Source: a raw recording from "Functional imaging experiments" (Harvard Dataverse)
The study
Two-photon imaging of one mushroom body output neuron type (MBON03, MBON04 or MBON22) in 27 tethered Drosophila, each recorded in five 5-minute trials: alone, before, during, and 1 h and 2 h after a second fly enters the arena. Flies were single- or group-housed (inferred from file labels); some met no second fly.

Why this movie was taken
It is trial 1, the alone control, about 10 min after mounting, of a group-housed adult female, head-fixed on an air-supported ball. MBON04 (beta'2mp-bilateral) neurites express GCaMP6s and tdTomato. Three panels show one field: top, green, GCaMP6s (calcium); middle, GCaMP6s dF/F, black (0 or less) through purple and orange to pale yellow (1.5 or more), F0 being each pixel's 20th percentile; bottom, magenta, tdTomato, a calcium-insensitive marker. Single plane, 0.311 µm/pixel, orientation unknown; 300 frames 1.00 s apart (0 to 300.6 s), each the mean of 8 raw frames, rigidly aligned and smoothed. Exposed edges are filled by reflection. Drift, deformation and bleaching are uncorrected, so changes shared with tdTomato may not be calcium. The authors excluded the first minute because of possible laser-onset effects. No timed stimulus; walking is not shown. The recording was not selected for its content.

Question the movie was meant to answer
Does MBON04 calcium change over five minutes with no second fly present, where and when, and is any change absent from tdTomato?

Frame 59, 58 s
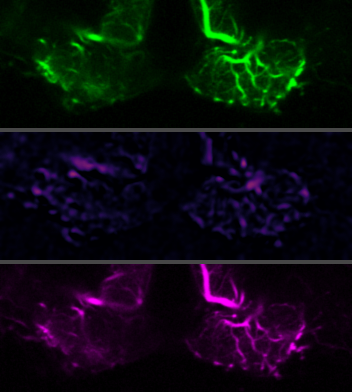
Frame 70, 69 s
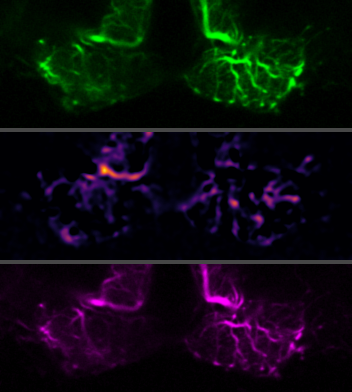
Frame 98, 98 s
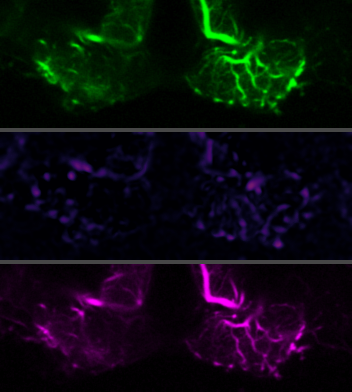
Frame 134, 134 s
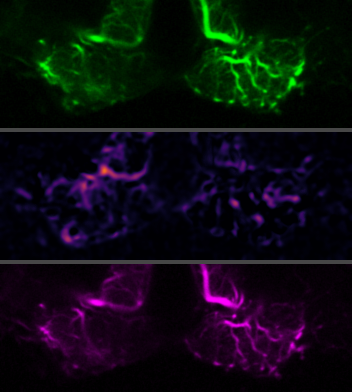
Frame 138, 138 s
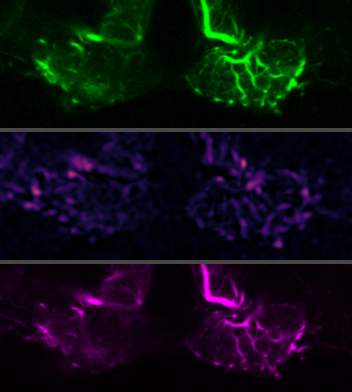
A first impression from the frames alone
Brief MBON04 calcium dips on both sides, each reversing within seconds, in a solitary fly. GCaMP6s relative to tdTomato fell and recovered on both sides around 47 s (about 12% down, 15% up), 63 s (about 9% down, 13 to 15% up) and 249 s (about 8% down from 245 s, recovered by 254 s). Closely matched tdTomato views do not share these changes, and a drop that recovers is not bleaching. In the 248 and 249 s frames the dF/F mosaic fades on both sides without the inner transverse process replacing it, unlike a change of view. Inference: ongoing activity is interrupted by inhibition or lost Kenyon-cell drive. The 47 s dip lies in the excluded first minute, and part of the 250 s rebound is displacement. The background does not describe interruptions of this kind.

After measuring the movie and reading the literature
Two-sided calcium dips resemble ordinary fluctuation
In one fly with no companion, the fine branches of a memory-output neuron type dim by a few percent and recover within seconds on both sides of the brain, but similar dips occur in all five recordings of this fly and are no deeper than its ordinary fluctuations would give.

What cannot be tested comes first. Only one fly, in five trials, could be opened. There is no GFP control, no measured input or voltage, and no frame-matched walking, so nothing here shows why MBON04 calcium falls.

The first reader saw GCaMP6s in the fine branches of this mushroom body output neuron dip and recover on both sides at 47, 63 and 249 s in a fly with no companion, and inferred interruption by inhibition or lost drive. The first two dips are clear: the green/red ratio falls 7-9% and rises 10-12%, on both sides, in 92-98% of neurite pixels, with well matched tdTomato views. The 47 s dip lies in the excluded first minute, and its recovery includes a 4% tdTomato rise on the left. The 249 s dip is weak on the right, beside a tissue shift. A fourth, at 96 s, was not listed.

Counting with one rule outside the first minute gives 29 dips in five trials. Eighteen stay below -1 SD on both sides after regression on tdTomato structure, including 4 of 7 in the alone trial; the other 11 may be displacement. Left and right traces correlate at 0.63-0.84 after that regression in 5 of 5 trials. The thick trunk changes less but is not silent. So shared, two-sided fluctuation is well supported in this fly. It is present with and without a second fly.

The interpretation fails for lack of any sign that dips are separate events. After regression, the deepest dip is no deeper than in random traces with the same spectrum in 5 of 5 trials. Rises of comparable size occur. The ratio rises faster than it falls in 5 of 5 trials, as expected if a slow indicator decays between bursts, but the asymmetry holds in only 3 of 5 trials in raw green and 3 of 5 after regression. I therefore treat bursts with gaps as plausible, not shown. One-second averaging alone does not create the skew; single-plane displacement could create individual dips.

Two-sided sharing is expected from anatomy: this cell type sends dense axons to both hemispheres. Calcium may rise a little after tissue shifts (65 events, pooled p=0.037), but in no trial on its own, and shifts can alter the ratio.

The nearest paper opened, PMC6395010, reports unstimulated and walking-linked activity across the fly brain. What is left is a modest example in one MBON type and one fly. The record does not mention it, and the source paper was not found, so it may be plotted there.

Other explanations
1. Active inhibition or lost Kenyon-cell drive (first reader), about 10%. For: real bilateral dips. Against: no excess depth in 5 of 5 trials after regression; no input measured. Lost drive cannot be told from an ordinary gap.
2. Displacement or deformation in a single plane, about 20% as the main cause overall, about 50% for 249 s. For: 11 of 29 dips do not survive regression on both sides; tdTomato rises 4% at 48 s; slow G/R correlates -0.65 with tdTomato PC1; rises are larger in lateral clumps. Against: 18 of 29 survive, and views are matched at 47 and 63 s.
3. Laser, detector gain or bleaching, about 5%. Against: trunk changes less, change reverses, ratio cancels shared power. For: the trunk is not wholly spared.
4. Movement-linked calcium (compatible with the best explanation): G/R rises 0.7% after tissue shifts pooled over 65 events (p=0.037), but in 0 of 5 trials alone (p 0.09-0.50), and shifts can change the ratio themselves. Cannot tell.

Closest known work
Nearest: PMC6395010 (opened, passages), whole-brain calcium in behaving flies without stimuli: global activity rises with walking and is lower at rest; some regions are spontaneously active. Same: unstimulated activity. Differs: not MBON04; its slow up/down switches are voltage signals in a nodulus and the protocerebral bridge. Left as new: only that two-sided fluctuations of a few percent are seen in MBON04 of one fly.
PMC10168698 (opened, passages): several neuron classes rise with walk bouts; cites mushroom body dopamine neurons tracking walking. No single-MBON trace in the passages read.
PMC4273437 (opened, passages): MBON-beta'2mp-bilateral sends dense axons to both hemispheres. Anatomy only.
PMC4273436 (opened, passages): MBON-04 listed as glutamatergic.
PMC4416108 (opened, passages): M4/6 odour responses; nothing on fluctuations under the searched words.
PMC4637407 (opened, passages): evoked gamma5beta'2 MBON calcium.

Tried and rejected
- Repeated frames: none; saturation 0.1% of pixels.
- Averaging: one-second box averaging of symmetric noise gives derivative skew -0.26 to 0.25, so averaging does not create the G/R skew (0.44-1.07), but residual skew in during (0.08) and 1 h (0.20) is within that range. Single-plane imaging and uncorrected deformation could produce individual dips. The display contrast is fixed per movie and cannot.
- tdTomato regression weakens but does not remove the dips: 18 of 29 remain bilateral.
- "Bursts with decay" as a firm claim: downgraded because the skew fails in 2 of 5 trials in green and in 2 of 5 after regression.
- Movement-triggered average: 0 of 5 trials significant, pooled p=0.037.
- before (to about 130 s) and during (first 10 s) excluded: tdTomato changes strongly.
- Opposite-sign events: raw rises of 5-6% at 131 and 136 s; in 2 h the after-regression rise at 114 s is unusual (p=0.031) and no dip is.

